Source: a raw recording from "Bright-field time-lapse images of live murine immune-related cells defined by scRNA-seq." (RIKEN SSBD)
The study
The depositors filmed single live mouse cells, then isolated each with an automated cell picker and profiled it by single-cell RNA sequencing, which gave its type. One set covers three cell lines (T cell, leukemia, hematopoietic progenitor), apparently imaged as a mixture (inferred from the file name); another covers primary blood CD4+ T, CD8+ T and B cells.

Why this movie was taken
It is one of many recordings pairing a cell's appearance over time with its sequencing-defined type. This cell was assigned to the hematopoietic progenitor line. No treatment, stimulus or control is recorded; medium, temperature and substrate are unknown. Single-panel greyscale bright field, one focal plane, Nikon Ti2-E, 20x objective. There is no fluorescent marker: brightness is optical contrast and depends on focus. 30 frames, 1 min apart, 0 to 29 min. The field is a 32 x 32 µm crop, enlarged 4x (0.08 µm per pixel as shown), with fixed contrast and no frame averaging. The crop appears to be re-centred on the cell in each frame (inferred), so travel across the dish cannot be read. Nothing in the frames is labelled.

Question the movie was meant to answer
What do the shape, outline and internal texture of a cell of this line look like in bright field, and do they change over about half an hour?

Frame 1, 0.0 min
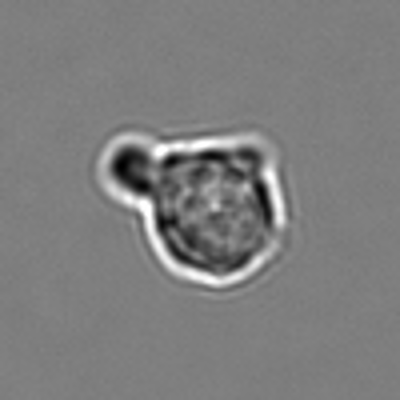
This is a single mouse hematopoietic progenitor-line cell, a blood-forming cell type usually grown in suspension. Its shape depends on membrane tension, on internal pressure and on the actomyosin cortex, the contractile actin layer beneath the membrane. In other cells, membrane that detaches locally from its cortex is pushed out by pressure as a rounded bleb, which typically expands in 10-30 s and is drawn back over 1-2 min [PMC4632591], while actin polymerisation drives broader protrusions. The movie asks whether this cell's outline and interior stay fixed or keep changing over half an hour, with sequencing supplying its identity afterwards.

At the start the cell is strongly polarised in shape rather than a resting sphere. Its body is about 11 µm across, with a flattened side, corners and a blunt point opposite, so cortical tension is probably uneven around it. From one corner a smooth knob about 4 µm wide bulges through a slightly narrowed neck. It shows none of the body's granular texture, which would suit an organelle-poor bleb or a uropod-like tail, although a small sphere lying off the focal plane would also look uniformly dark; an attached small cell or fragment is also possible, and one frame cannot decide. The mottled interior probably reflects nucleus and organelles together, with no distinct nuclear boundary. The continuous, sharp outline gives no sign of lysis.

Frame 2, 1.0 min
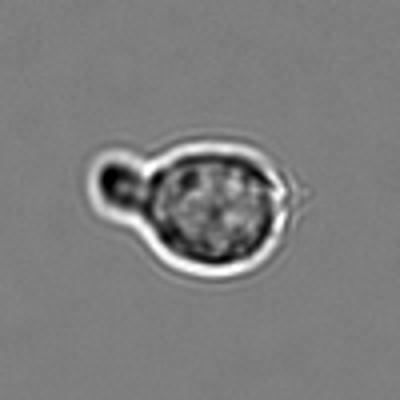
The progenitor cell has remodelled its body within a minute while keeping its knob. The flattened side, corners and blunt point have given way to a smooth oval, roughly 11 by 9 µm, with the knob at one end. Such fast rounding suggests that the actomyosin cortex pulled in or released its local protrusions and now spreads tension more evenly, although a tilt or roll of the cell could also hide corners.

The knob keeps its width of about 4 µm, and its lower flank now slopes smoothly into the body, which favours a cell extension over an attached fragment without proving it. In other cells many blebs retract within a minute or two, so a uropod-like tail becomes somewhat more plausible. At the opposite end the outline is pinched and bright, perhaps a small membrane tip or a focusing effect. The interior mottling is rearranged and coarser, probably through organelle movement, rotation or focus. The rim still shows no sign of lysis.

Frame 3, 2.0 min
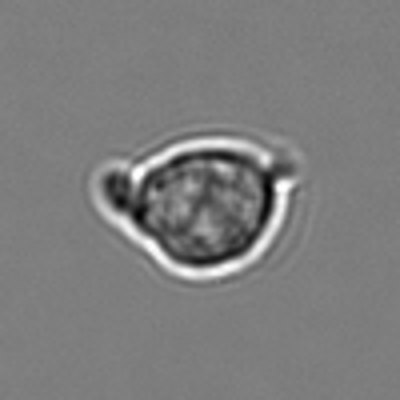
The progenitor cell is pushing out a small protrusion at the end opposite its knob, while the knob itself stands out about a third less than a minute ago. The pinched tip of the last frame now looks like the start of this protrusion: a faint lobe, roughly 2 µm across, emerges there through a gap in the bright rim. Its low contrast suggests that it is thin, organelle-poor or out of focus. Probably the cortex gave way locally and pressure pushed out a bleb, but an actin-driven protrusion would look similar here.

The knob's lower flank now merges into the body along a nearly straight edge. Cytoplasm may be flowing back into the body as the cortex contracts, but tilting out of the focal plane would shorten the knob just as well, and one frame cannot separate these. Its nature, whether bleb, tail or attached fragment, therefore stays open.

The body stays oval with a continuous outline elsewhere, so the visible remodelling is concentrated at its two ends. The interior mottling has shifted again, its cause still unresolved.

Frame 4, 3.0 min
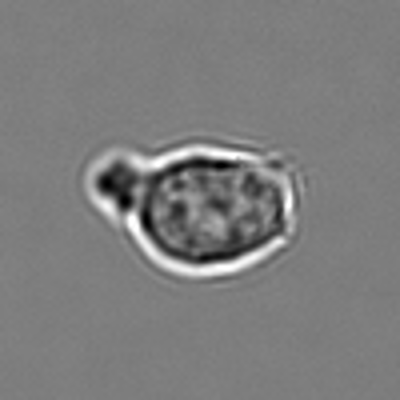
The progenitor cell has lengthened along the axis between its two active ends, again with a distinct knob at one end and now a broad, blunt end opposite. The body is slightly narrower, about 8.6 µm across against 9.2 µm a minute ago, and slightly longer, as if cortical contraction along the flanks pushed cytoplasm toward the ends; a roll could contribute.

The knob stands out again, about 4 µm wide with a notch on each side, so its shortening lasted no more than about two minutes. Persistence over three minutes makes a simple short-lived bleb less likely and a uropod-like tail more plausible, though an attached fragment is not excluded.

At the other end, the small lobe has shrunk to a faint remnant at a corner, while granular cytoplasm fills a wider front with a thinner rim. The lobe was probably withdrawn or absorbed into this broader protrusion, perhaps actin-driven. The shape resembles a migrating leukocyte, but re-centring hides any travel.

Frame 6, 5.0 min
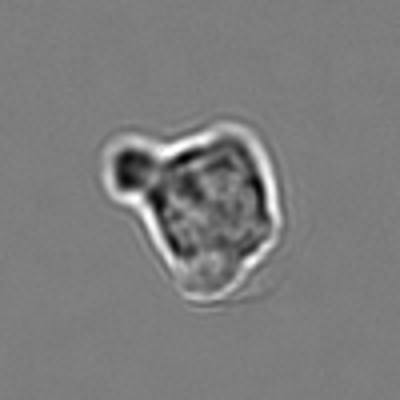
The progenitor cell has shifted its protrusive activity to a different part of its surface while keeping the knob. By 4 min a paler lobe had formed at the end opposite the knob, with a small faint projection beyond it. One minute later that site is a closed, smooth margin, and a pale lobe about 5 µm wide and 3 µm deep bulges from a flank roughly at right angles to the knob.

Probably one protrusion collapsed while another formed, although the body could have rolled or pivoted around the knob, carrying the same lobe with it. Coarse granules stop at the lobe's base, suggesting that cytosol entered ahead of the larger organelles. Its rounded edge suits a bleb, but a very thin, faint fold runs out beside it, outside the bright rim, so an actin-supported sheet may be spreading at the same place and actin-driven growth is not excluded.

The knob, still about 4 µm wide with a clear neck, has now lasted five minutes, so a simple transient bleb is unlikely. Because front and knob no longer lie opposite each other, the migrating-leukocyte comparison at 3 min is weakened.

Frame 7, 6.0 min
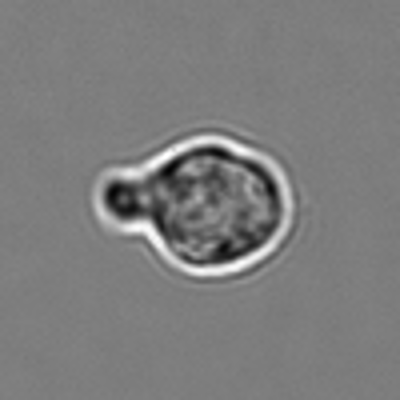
The progenitor cell has withdrawn the pale lobe and rounded up, much as it did at 1 min. The body is now a smooth near-circle about 9-10 µm across, apart from a slight shoulder on one flank, and granular cytoplasm again lies close beneath the rim all round. Probably the actomyosin cortex re-formed or contracted under the lobe and drove its cytosol back, evening out tension. Loss within a minute suits a bleb, but actin-driven protrusions can collapse as quickly, and a roll could have put the lobe above or below focus.

The knob alone persists, still near 4 µm wide, on a short, thick stalk: the upper notch has opened into a smooth slope, leaving little constriction. This continuity favours a stable extension of the cell, such as a uropod-like tail, over an attached fragment, without proving it. A bright spot inside the knob could be a vesicle or simply light focused by its curved surface.

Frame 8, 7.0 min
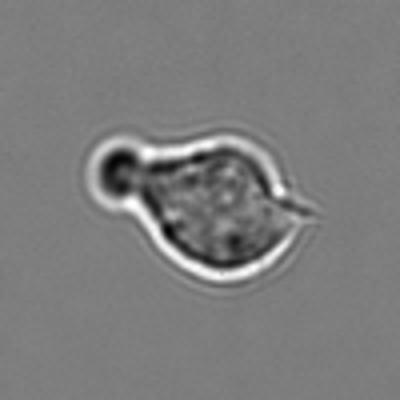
The progenitor cell has broken its rounded state within a minute and repolarised, sending out a pointed protrusion roughly opposite the knob. The smooth rim there has opened, and a thin spike, about 3 µm long and under 1 µm wide, tapers outward from a paler, finely granular corner of the body. So thin and straight a shape is hard to make by pressure alone, so it is probably actin-driven: a filopodium-like bundle, or a thin sheet seen edge-on. A retraction fibre is also possible if the cell touches the substrate. This suggests that the cell makes actin-driven protrusions as well as bleb-like lobes.

The body now tapers toward the knob, its upper flank drawn nearly straight, as if cortical tension had shifted. The knob keeps its width, but its neck has narrowed again and it sits nearer that flank, so its junction is flexible. Its bright spot is now a diffuse patch facing the neck, which leaves vesicle or optics undecided. Renewed front-to-knob polarity partly restores the migrating-leukocyte comparison.

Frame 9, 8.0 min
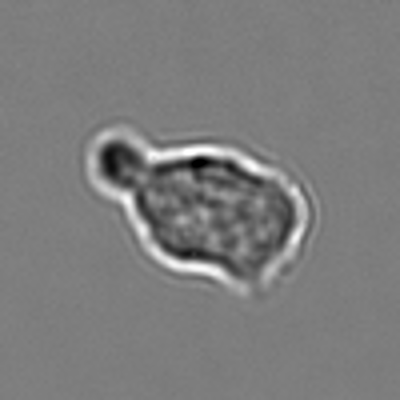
The progenitor cell has replaced its spike with a broad, blunt front and stretched along the axis to the knob. The body has narrowed modestly, from about 9.5 to 8.8 µm, and lengthened slightly, with shallow indentations on both flanks just behind the front. Cortical contraction there probably squeezes cytoplasm forward, as suggested at 3 min, though a roll could also narrow the outline. Granules now fill the front almost to its thin rim, unlike the pale lobe at 5 min, so the organelles have moved in with the cytosol.

The spike lasted less than two minutes, which suits a dynamic actin structure, although a released retraction fibre or a shift in focus remains possible. At one corner of the front the rim opens into a short, faint point, either a new protrusion or the old spike site carried round.

The knob tilts on its neck but persists. Having rounded at 1 and 6 min and elongated at 3 and 8 min, the body seems to alternate between these states while the knob endures.

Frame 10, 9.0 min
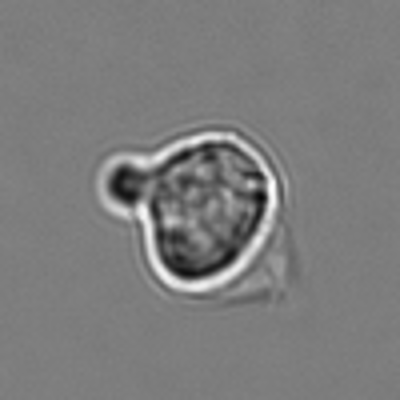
The progenitor cell has pulled its granular cytoplasm back from the broad front and rounded up into a wide, smooth teardrop, but a very thin sheet of cell remains outside the body. The dents on both flanks are gone and a thick rim closes off the former front. Beyond it, a faint, roughly triangular veil reaches about 3 µm, with straight, ridge-like edges and no granules. So thin and angular a shape suits an actin-supported, lamellipodium-like sheet or ruffle better than a pressure-inflated bleb. It may have grown within this minute, or it may be membrane left stretched out as the body contracted, perhaps held to the substrate.

The veil lies on the side where the spike and faint point appeared, so those were perhaps folds or edges of a similar sheet, an option raised at 7 min. The knob persists on its short neck through another rounding, again apparently independent of the body's cycle. A bright spot between dark patches near the rim could be a vesicle or a membrane fold.

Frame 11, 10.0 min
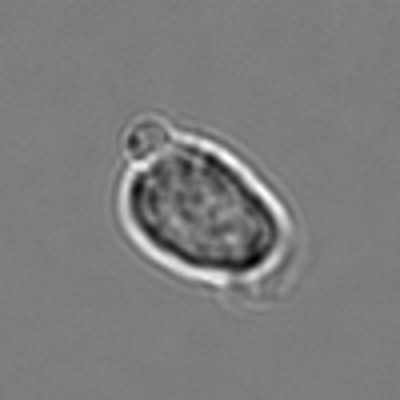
The progenitor cell has swung back to its elongated state, stretching into an oval about 13 µm long with a thin front opposite the knob, so the alternation noted at 8 min continues. The front persists from the veil at 9 min, but its straight ridges have become a faint, curved skirt about 2-3 µm deep around that end, with small folds at a gap in the bright rim. That rounded edge suits a spreading actin-supported sheet better than membrane left stretched behind anchors, although a shallow bleb is possible. Granules still stop at the body's margin, so the organelles have not followed.

The knob has shifted by nearly 40° round the body, bringing it into line with the front, which has hardly moved; knob and front can therefore turn separately. The knob keeps nearly its width but has lost its neck and turned from dark to pale with fine internal texture, as if it had flattened or come closer to the focal plane. A bright boundary now crosses much of its base. It may overlap the body, or a membrane may separate them, so an attached small cell or fragment becomes somewhat more plausible again.

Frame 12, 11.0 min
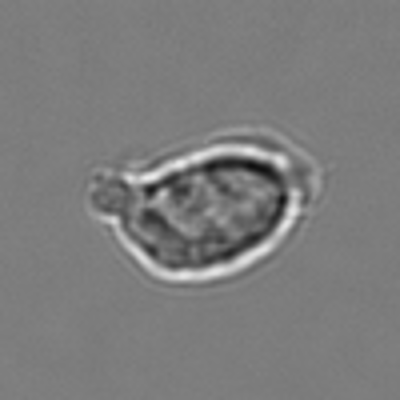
The progenitor cell has pivoted with its polarity intact: knob and thin front have both swung the same way, the knob by about 50°, and still lie at roughly opposite ends. That suits a loosely held cell turning as a unit better than a new front forming. The turn returns the knob close to its direction at 9 min, as if it were drawn back to a preferred orientation. The faint skirt now also runs along one flank, so the front may be spreading sideways too. It still excludes granules, as expected of a thin actin-supported sheet.

The body remains elongated but tapers strongly toward the knob, perhaps because cortical contraction there is drawing that end in. The bright boundary across the knob's base has gone, replaced by a broad, grey bridge. This weakens the separating-membrane reading at 10 min and again favours a continuous, uropod-like extension, although overlap could hide a junction.

Inside, an oblique dark line separates the mottled bulk from a smoother crescent along the flank near the knob. It could be a nuclear edge or a surface fold; without a nuclear marker neither can be confirmed.

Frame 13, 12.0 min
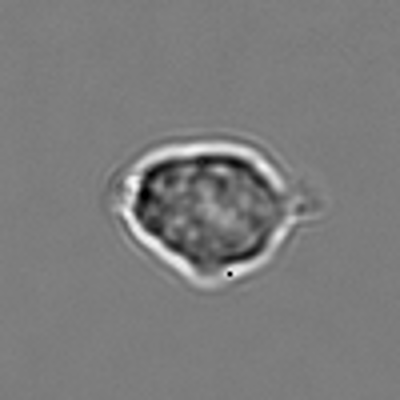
The progenitor cell has almost lost its knob from view within a minute, for the first time since filming began. Where the knob joined, the rim is now closed, with a lumpy bright patch over a dark spot and a very faint cap reaching about 1-1.5 µm beyond, perhaps the knob's crumpled or flattened remnant. The body has also shortened and widened, losing its taper. This could be a uropod-like tail pulled in by actomyosin contraction, its cytoplasm returning to the body. But the knob had already turned pale at 10 and 11 min, so it may equally have thinned or tilted above or below the body; clean detachment is less likely, as no fragment lies nearby.

The opposite end keeps its polarity, but the skirt has shrunk to a thin projection about 3 µm long, so the actin-supported sheet has probably folded or withdrawn too. On one flank, grey cytoplasm fills a new blunt corner where the dark inner margin is interrupted, possibly a starting bulge or the hidden knob overlapping the edge. The oblique internal line has gone, which slightly favours a surface fold over a nuclear edge.

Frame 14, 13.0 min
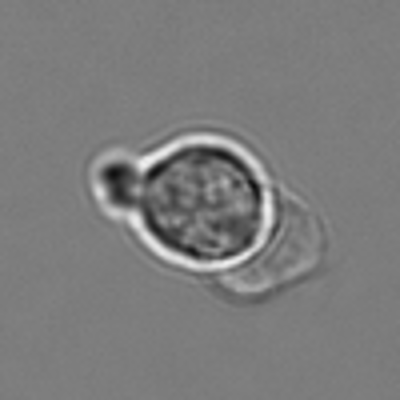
The progenitor cell has regained its front-to-knob polarity, rounding its body while spreading the largest thin sheet so far opposite the knob. The sheet reaches about 4 µm beyond the rim and spans roughly 9 µm, with two rounded lobes and faint internal creases. It carries no coarse granules, and a continuous rim closes the body behind it. This suits a ruffling, actin-supported lamellipodium: in neutrophil-like cells such free-standing actin sheets are under 0.75 µm thick, and pseudopods grow at 10 µm per minute or more [PMC5614560], so this size within a minute is plausible, though a flattened bleb is not excluded. It fills the sector between the projection and the blunt corner seen at 12 min, so those were perhaps its early edges.

The knob is back at the same end, about 4 µm wide, dark and necked. Its quick return at similar size suggests that at 12 min it was hidden above, below or out of focus, although retraction and re-extension remain possible. Clean detachment now looks very unlikely. The rounded body with its sheet out, as at 9 min, suggests that body contraction and thin-sheet spreading can occur together.

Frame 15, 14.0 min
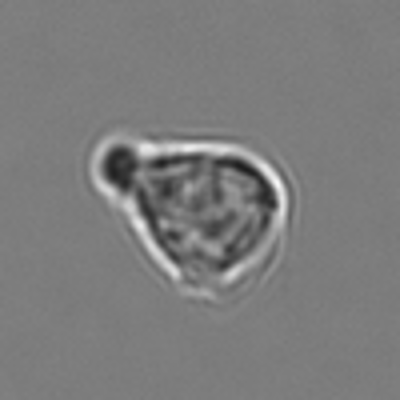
The progenitor cell has withdrawn most of its broad thin sheet within a minute and concentrated its edge activity in one small corner. There the bright rim opens over about 3 µm, and finely textured cytoplasm reaches a faint, curved cap 1-2 µm beyond. This suits an actin-supported front that has collapsed except for one lobe, though a new bleb where the cortex has weakened is possible. Because this corner lies roughly at right angles to the knob, the front-to-knob polarity of 13 min has loosened, as at 5 min.

The body has changed from round to a rounded triangle, with nearly straight flanks running from the knob, as if cortical tension were stretched between knob and new corner. Along the flank that bore the sheet, the rim is thinner and parallel lines run just inside; these are probably membrane folds from the withdrawn sheet, or part of it now overlying the body. The dark, compact knob persists at one corner, its neck shorter.

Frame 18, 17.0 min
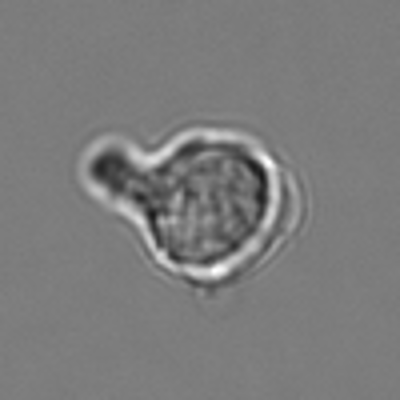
The progenitor cell first returned its front to the end opposite the knob, then, within the last minute, drew its rear out into a long, open stalk. By 15 min the corner front had closed and a small gap in the rim had appeared opposite the knob; at 16 min the body was still oval, with thin folds there. Now the body is rounder, and a smooth, granule-free crescent reaches about 2 µm beyond its rim, probably an actin-supported sheet spreading again, though a shallow bleb is possible.

The knob, set off by a boundary across its base at 15 and 16 min, now sits on a broad stalk that doubles its reach to roughly 5 µm. Mottled cytoplasm runs into it without a visible partition, the best evidence yet for a continuous, uropod-like tail over an attached fragment, although overlap could mimic this. Contraction of the cell rear probably squeezed cytoplasm into the stalk; a roll bringing a hidden stalk into profile would look similar.

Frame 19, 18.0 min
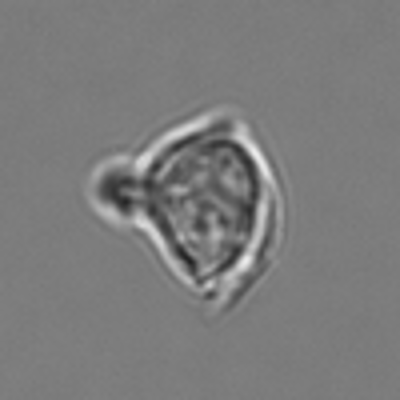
The progenitor cell has widened across its knob-to-front axis, changing from a round body into a fan with a corner on each side. Corner to corner it now spans about 13-14 µm, up from roughly 10 µm across the round body a minute ago, and nearly straight flanks run from the knob to both corners. Probably actin-supported membrane is spreading or pulling at the corners while cortical tension straightens the edges between them; a partial roll could also contribute. One corner holds a smooth, granule-free cap, and at the other the granular cytoplasm tapers to a point beside a thin fold. The sheet opposite the knob has narrowed to about 1 µm along its middle but extends toward this second corner, so it has probably shifted sideways.

The stalk has shortened within the same minute, bringing the rounded knob back against the body with a clear neck, perhaps as its cytoplasm was drawn inward. A pale streak enters the neck, but a dark band crosses the base, so the continuity seen at 17 min is neither strengthened nor ruled out. Oblique bands inside could be folds or a nuclear edge.

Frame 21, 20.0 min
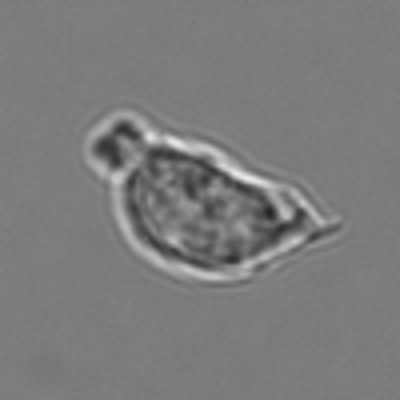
The progenitor cell has gone through another round of contraction then elongation, gathering its sheet into one pointed end. By 19 min both corners had gone and the body had rounded, while a granule-free, creased veil reached about 5 µm beyond the rim roughly opposite the knob, farther than at 13 min. A minute later the body has stretched to about 14 by 8.5 µm, and mottled cytoplasm wedges into the veil's base, leaving a narrow, folded tip. This repeats the 9-10 min sequence, except that granular cytoplasm now follows: probably actin extended the sheet, then cortical contraction squeezed the body into it. The straight edges converging on a fine point could instead be membrane held to the substrate and pulled taut; with the bulk of the cell near the knob, that end might even be trailing.

The knob was pressed against the body behind a bright boundary at 19 min; now a pale bridge crosses its base, modestly favouring continuity, though overlap remains possible.

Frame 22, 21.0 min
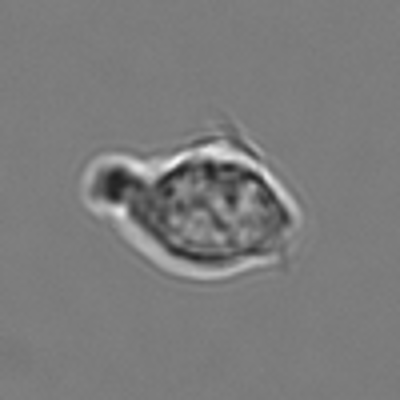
The progenitor cell has pulled in its pointed end within a minute and moved its thin-sheet activity to a flank. The body has shortened to roughly 12-13 µm, and the flank that ran nearly straight toward the tip now bulges into a dome, as expected if tension along it was released. Actomyosin contraction, collapse of the actin supporting the tip, or release from the substrate could each explain this. A small gap in the rim near the former tip may mark its remnant. Along the domed flank, faint straight ridges now reach about 2 µm beyond the rim, with no granules between them. They are probably folds of a new actin-supported sheet, although a roll could have carried the old veil there.

The knob is again dark and compact, but a broad bridge of mottled cytoplasm now joins it to the body without a visible partition. As at 17 min, this favours a continuous, uropod-like extension, though overlap could still mimic it.

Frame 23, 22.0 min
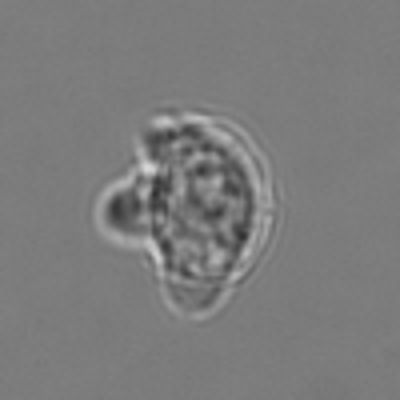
The progenitor cell has redirected its elongation within a minute: it now stretches across the knob axis instead of along it, with a smooth lobe at one end. The granular body is about 13 by 8 µm, and the knob sits midway along its concave flank. Cortical tension probably redistributed, although the body could have pivoted around the knob or rolled.

The lobe, roughly 5 µm wide and 3 µm deep, has a rounded edge and fine texture, and coarse granules stop at a thin arc across its base. In other cells, membrane lifting off the cortex can leave the old actin layer behind as such a line, so a bleb is the likeliest reading, as at 5 min; an actin-driven lobe overlapped by the body's edge is possible. A second contour follows the convex flank opposite the knob, perhaps a narrow sheet or partly an optical fringe.

The knob now meets the body along a broad base crossed by a dark line with pale spots, so the continuity suggested at 21 min is less clear; the line may be overlap or a real partition.

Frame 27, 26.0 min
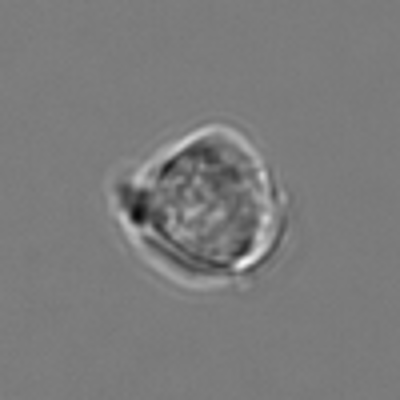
The progenitor cell passed from a two-sided spread to a compact state, its projected outline shrinking by about a fifth between 23 and 26 min, and its knob is now much reduced. At 23 min it had lengthened along the knob axis again, with a creased, granule-free veil opposite the knob and a broad, smooth lobe along the flank next to the knob. A minute later that veil had curled into a ruffle, which suits an actin-supported sheet, a straight fold crossed the body's edge, and one tapering outline enclosed knob and body.

At 25 min the granular body had rounded to about 10 µm, and textured cytoplasm ran from a tail some 4-5 µm long into its flank. These two views favour a continuous, uropod-like extension, although in one focal plane the round body could simply lie over part of the tail. Now only a small dark nub projects: actomyosin contraction may have drawn the tail in, but the near-disappearance at 12 min and return at 13 min warn that it may equally be tilted from view.

A smooth crescent about 2 µm deep lies along one flank, as at 25 min. If it continues the lobe of 22-23 min, such persistence weakens the bleb reading and favours a thin sheet, but folding at 24 min obscures the link.

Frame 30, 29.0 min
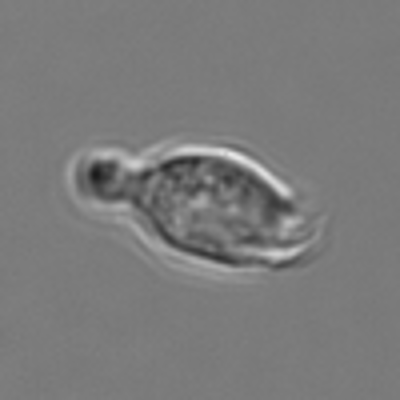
The progenitor cell ends the film stretched out again, about 20 µm from knob to front tip, much the same length as at 20 min, after re-establishing its polarity within a minute. By 27 min the knob was out again on a broad, tapering stalk, with a creased, granule-free veil opposite; at 28 min the body had bent toward one flank and the knob had blurred. Now the body has narrowed to about 8 µm, its slimmest so far, and the veil has become curved folds at an open front, probably actin-supported ruffles, while flank contraction may squeeze cytoplasm lengthwise.

The knob's rapid return at its usual 4 µm width makes tilting a likely reason for its near-loss at 26 min, and its blurring at 28 min shows that its focus changes. Grey cytoplasm fills its neck without a visible partition, further favouring a uropod-like tail.

Over half an hour, the outline changes nearly every minute, whereas the knob recurs. The interior stays mottled, but since about 25 min its grain looks finer, and the bright rim has lost roughly half its early contrast; a focus change would explain both. The motion resembles leukocyte motility, but re-centring hides whether the cell travels.

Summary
This progenitor-line cell keeps a lasting knob at one end while repeatedly remodelling the rest of its edge. Probably actomyosin contraction rounds or squeezes the body and actin assembly spreads thin, granule-free sheets, with occasional blebs where the cortex yields; no marker tests this.

It began angular with a 4 µm knob at one corner (0 min), rounded at 1 min, elongated at 3, put out a pale lobe from a flank at 5 and withdrew it by 6. A spike appeared at 7 min and a thin veil at 9, followed by elongation at 10-11. The knob turned pale at 10-11 min and shrank to a faint remnant at 12, but returned at 13 with a broad, two-lobed sheet opposite. The cell fanned out at 18 min, rounded at 19, stretched to about 20 µm at 20 and compacted at 25-26. It ended about as long as at 20 min and slimmer, with folds at the front and the knob on a stalk (29 min). No sign of lysis and no division was seen.

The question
Partly answered. The outline changes nearly every minute: angular at 0 min, nearly round with a knob at 6, a tapered oval with a thin skirt at 11, a fan at 18 and a long, narrow form at 29. A knob of similar width recurs throughout, usually on the far side from the thin sheets. The interior stays mottled, but its pattern rearranges and no nucleus can be outlined with confidence. The rim loses roughly half its contrast during the film, and the grain looks finer from about 25 min. Contrast drifts the opposite way in another cell's recording from the same plate, so this is probably focus rather than a change in the cell. So the movie clearly shows that this cell's shape is dynamic, but leaves the internal texture uncertain. It may not be typical: of three other cells of this line filmed the same way, two stayed rounder with small bumps, and one deformed and made a similar necked knob for several minutes before becoming round again. Re-centring hides travel.

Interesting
1. The knob points within about 30° of the same direction in nearly every frame, with a swing of about 40° at 10 min that reversed within a minute. A freely tumbling cell should lose its orientation, so a stable uropod-like rear or an anchorage at the knob may hold it. Cultured human CD34+ progenitors do form uropods, with CD44 and moesin there and actin at the opposite edge [PMC2794375]. I am confident of the persistence, but only moderately of a uropod. Membrane dye with 3D imaging would test continuity; CD44, phospho-ERM and myosin labelling would test identity.

2. Coarse granules stay out of the thin sheets, but cytoplasm wedged into the veil's base at 20 min. Sheet extension may precede contraction that drives the body forward. Confidence is moderate for the exclusion and low for the sequence. Lifeact and myosin reporters at a few seconds per frame, with Arp2/3 or ROCK inhibition, could test it.

3. Rounding and elongation alternate (for example 6 to 8, 9 to 10 and 19 to 20 min), perhaps reflecting pulsed contractility. Confidence is low, because rolling contributes and leukocyte pseudopods can grow at 10-100 µm per minute [PMC5614560], far too fast for one-minute sampling. Faster volumetric imaging of many cells, with a RhoA sensor, would show whether pulses exist.

